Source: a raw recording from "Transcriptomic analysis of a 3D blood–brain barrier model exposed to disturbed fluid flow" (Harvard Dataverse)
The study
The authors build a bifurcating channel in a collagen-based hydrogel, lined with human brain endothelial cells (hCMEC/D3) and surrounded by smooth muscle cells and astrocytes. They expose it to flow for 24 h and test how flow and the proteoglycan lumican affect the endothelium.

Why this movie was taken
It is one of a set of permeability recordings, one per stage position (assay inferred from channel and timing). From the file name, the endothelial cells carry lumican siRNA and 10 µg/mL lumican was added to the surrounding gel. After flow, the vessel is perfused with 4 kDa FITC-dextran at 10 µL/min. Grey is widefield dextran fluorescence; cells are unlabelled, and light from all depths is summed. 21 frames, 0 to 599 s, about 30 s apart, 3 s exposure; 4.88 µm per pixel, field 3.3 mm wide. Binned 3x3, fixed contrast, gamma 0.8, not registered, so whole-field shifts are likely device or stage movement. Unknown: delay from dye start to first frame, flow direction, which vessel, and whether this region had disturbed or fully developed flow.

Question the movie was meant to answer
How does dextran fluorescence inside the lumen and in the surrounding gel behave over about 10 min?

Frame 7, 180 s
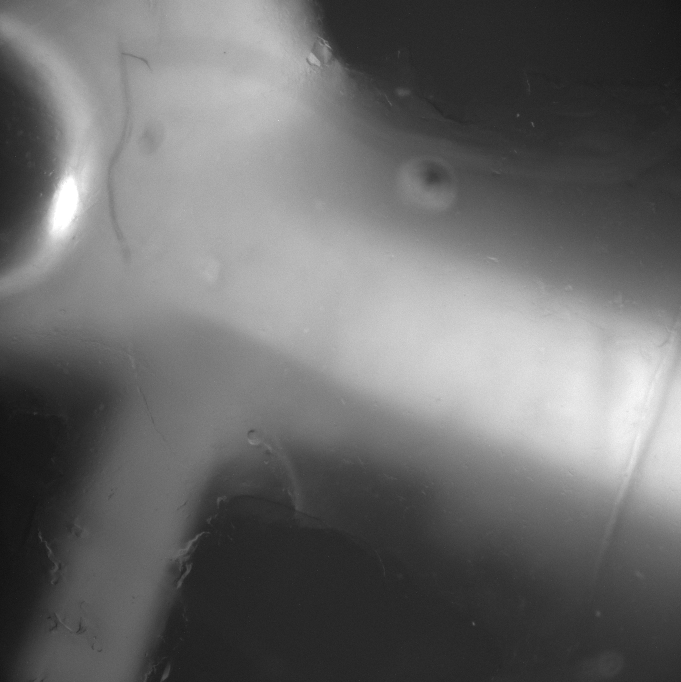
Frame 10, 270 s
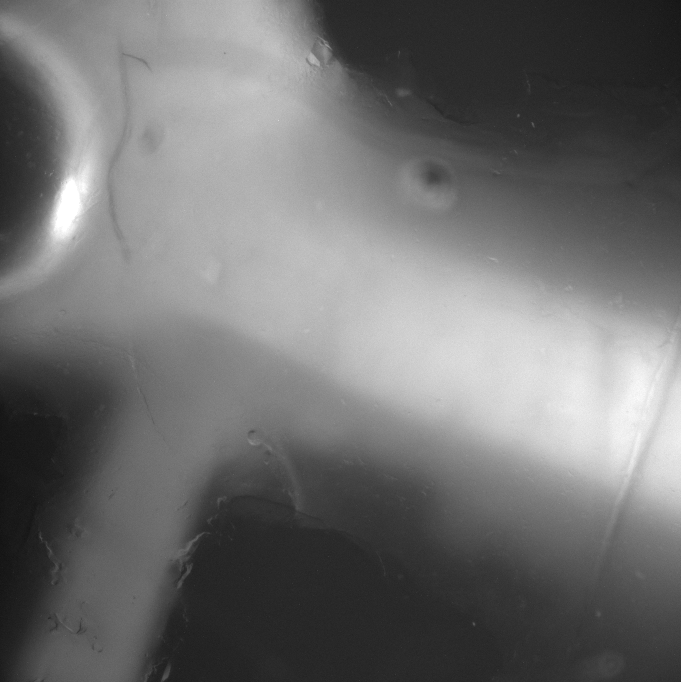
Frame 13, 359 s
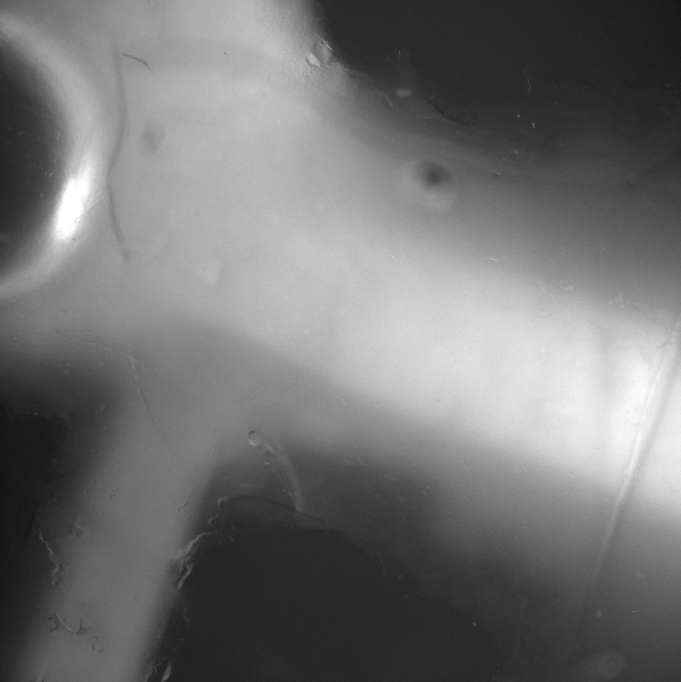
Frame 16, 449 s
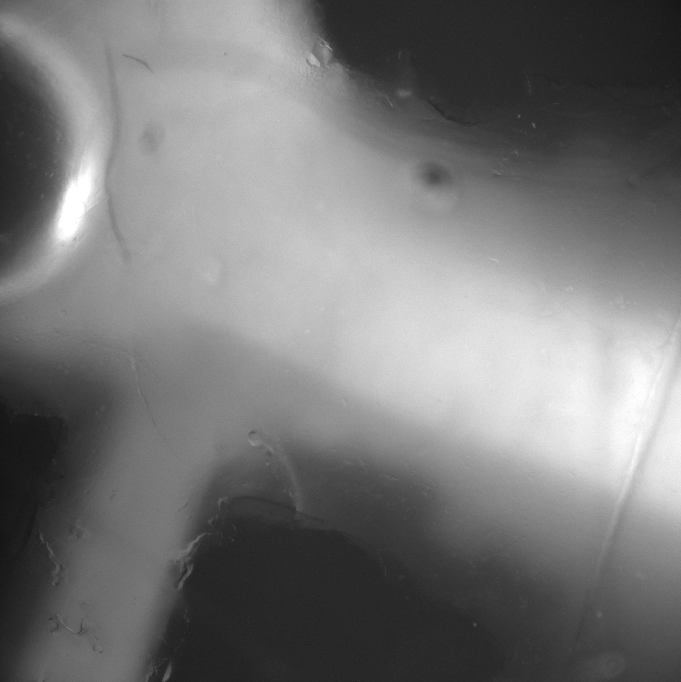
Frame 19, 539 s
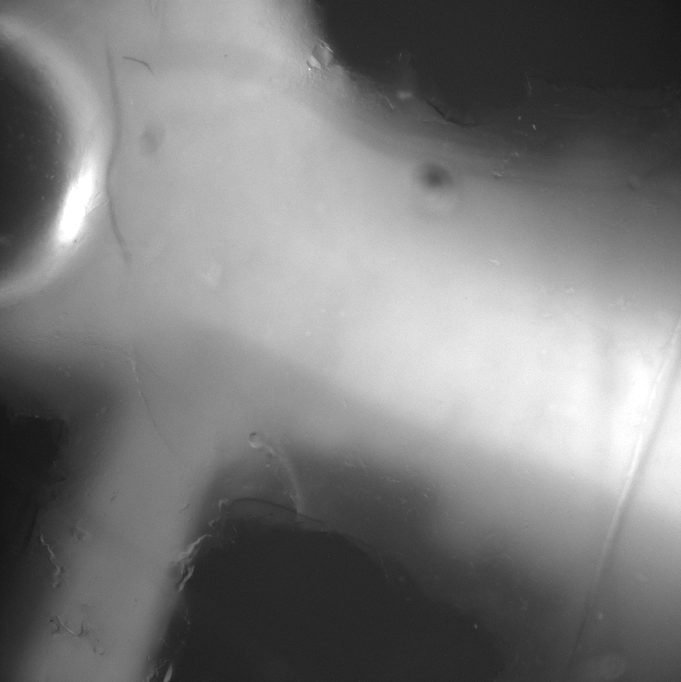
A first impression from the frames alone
The broad branch's crotch-side 'wall' may be a fluid interface rather than endothelium. Seen: between 120 and 150 s the boundary at the narrow branch's mouth sharpens. In the close-ups the crotch-side margin of the broad branch also becomes straighter and crisper in the same step. From then on the two look like one continuous straight line. The grey band outside that line is close in brightness to the narrow branch and joins it without an obvious edge. Established: side-by-side laminar streams mix only by diffusion, whereas a cell-lined wall should not sharpen within 30 s. Inference: part of the region read as leaking gel could be dye-poor fluid, either a stream from the narrow branch or a shallow or stagnant layer, that gains dextran across a liquid interface. The true wall would then be the sharp dark outline farther out. This would weaken the leakage reading on this flank and lead to a wrong permeability value. The notes cite the margin's fixed position as support for leakage but do not consider that the margin shares the stream step.

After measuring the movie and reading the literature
Dye edge in a lab-grown vessel shifts suddenly
In one recording of a lab-grown brain vessel, a bright dye edge that looks like the vessel wall sharpens within 30 seconds, just as the side branch dims, so it is probably at least partly a border between two flowing liquids, although most of the slow dye spread beyond it still looks like leakage.

The vessel is a collagen channel lined with brain endothelial cells and perfused with dextran. The assay treats the bright edge as the cell-lined wall and dye beyond it as having crossed the barrier. In one movie, on one flank, that is unsafe. Wall position, flow direction and cause could not be tested here: that needs a wall stain, beads and optical sections.

Seen. In 1 of 20 intervals (120-150 s) the narrow branch's mouth dims by about 10% while trunk and dark gel stay constant. In the same interval the crotch-side margin sharpens at all five sites that could be fitted on both sides of the step. A strip inside the margin gains dye and a strip outside loses it relative to trend, at nine of nine positions. The core, opposite flank and farther gel do not respond. The loss zone is continuous with the dimming branch. Drift, focus and illumination do not explain this.

Against. Along the broad branch the outer strip in raw brightness mostly pauses; its lowest values go slightly negative at four of seven positions. Smaller fluctuations of the inner margin do follow the mouth (r=0.95) and left stub (r=0.92), but inner and outer strips are in antiphase in only 10 of 20 intervals, though in 3 of 3 large ones. The outer loss thus rests mainly on one event.

Could projection or processing produce it? Widefield light is summed through depth and blurred. A model with blur of 9-12 px fits best if the losing source extends to T 34-46, beyond the sharpened margin (T about 14-23), and stopping it at T 14-18 fits worse at six of six sites. Registration, detrending and gamma inversion cannot create a one-interval change confined to one flank. Non-Gaussian blur or out-of-plane lumen light remains possible.

Inferred. The simplest account is bright trunk fluid and dimmer narrow-branch fluid flowing side by side, with an interface that moved when the flow split changed. A brief pause in gel filling is a weaker rival. The growing bubble does not jump at the step.

The first reader's stronger claim, that the wall is the far dark outline, is not supported: the band at T 75-120 ignores the step and fills smoothly, and the opposite flank fills as strongly without a step. Leakage remains the best reading there. Any bias for a region hugging the margin is modest.

None of five other movies shows such a step, two being comparable for half their length. The passages read of the source paper report no streams. Movable laminar interfaces are known (PMC2653636). What is new is one unplanned instance in this assay: a caution about choosing the wall, not new biology.

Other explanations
(a) The margin is the wall and a dye-poor layer just inside it was replaced. Explains the inner gain, not the outer loss, unless blur is wide or non-Gaussian; the blur test disfavours it at 6 of 6 sites. About 15%. 
(b) Flow of fluid through the wall briefly stopped or reversed, so gel filling paused. The raw pause fits this better than I first allowed; it does not by itself explain inner gain, narrow-branch dimming and the continuous contour, nor why T 75-120 and the opposite flank did not pause. About 8%. 
(c) Wall or gel movement: outward movement gives gain only; upper edge and debris did not move. About 5%. 
(d) Focus, lamp or stage jump: opposite edge, trunk, background and debris unchanged. Under 3%. 
(e) Opposite flow direction (the narrow branch draws a near-wall dye-poor layer): still a fluid interface; not excluded. 
(f) Trigger by bubble, clearing of a block or pump change: untested; the bubble shows no jump.

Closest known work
Nearest opened: PMC2653636 (passages): two co-flowing streams in a cell-lined microchannel whose interface shifts sideways as inlet flow rates change. Same physics; differs in being deliberate, two-inlet and without a gel leakage assay. What is left as new is only the setting: an unplanned shift, once, at the apparent wall of a gel-vessel permeability recording. 
PMC4407724 (opened, passages): bubbles alter channel geometry and disturb neighbouring dyed streams; here no bubble jump accompanies the step. 
PMC9700938 (source, opened, passages): same device and assay, no interface mentioned in what was read. 
PMC5517621 (not opened, abstract): stable interface between confluent laminar flows; background. 
Seven searches returned no report of a fluid interface taken for the wall in such an assay.

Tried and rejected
Image shift, focus and lamp change as cause. Bubble jump at the step (none). Lumen width as wall locator (ambiguous). Second pre-step edge as wall marker: a clear one appears only at s=372 (T 41) of 8 sites, so it is not used. Whole flank as pure lumen fluid: only 23-35% of the frame 6-21 gain from the lobe outward lies in the responding strip, at 6 positions. Slopes through the paper's formula: 1.2e-5 cm/s in the strip, 9.6e-6 at T 60-100; no background subtraction and display values, so only the ratio is useful. Sister position: lower-edge fluctuations correlate with the main margin (r=-0.79, step excluded) but nothing happens there at the big step, and the changes are about 0.3 px; a lead only. Withdrawn from my first draft: that the outer strip showed a fall reversing its trend everywhere (a check shows mainly a pause), and that smaller events generally repeat the antiphase. A check failed on a syntax error.

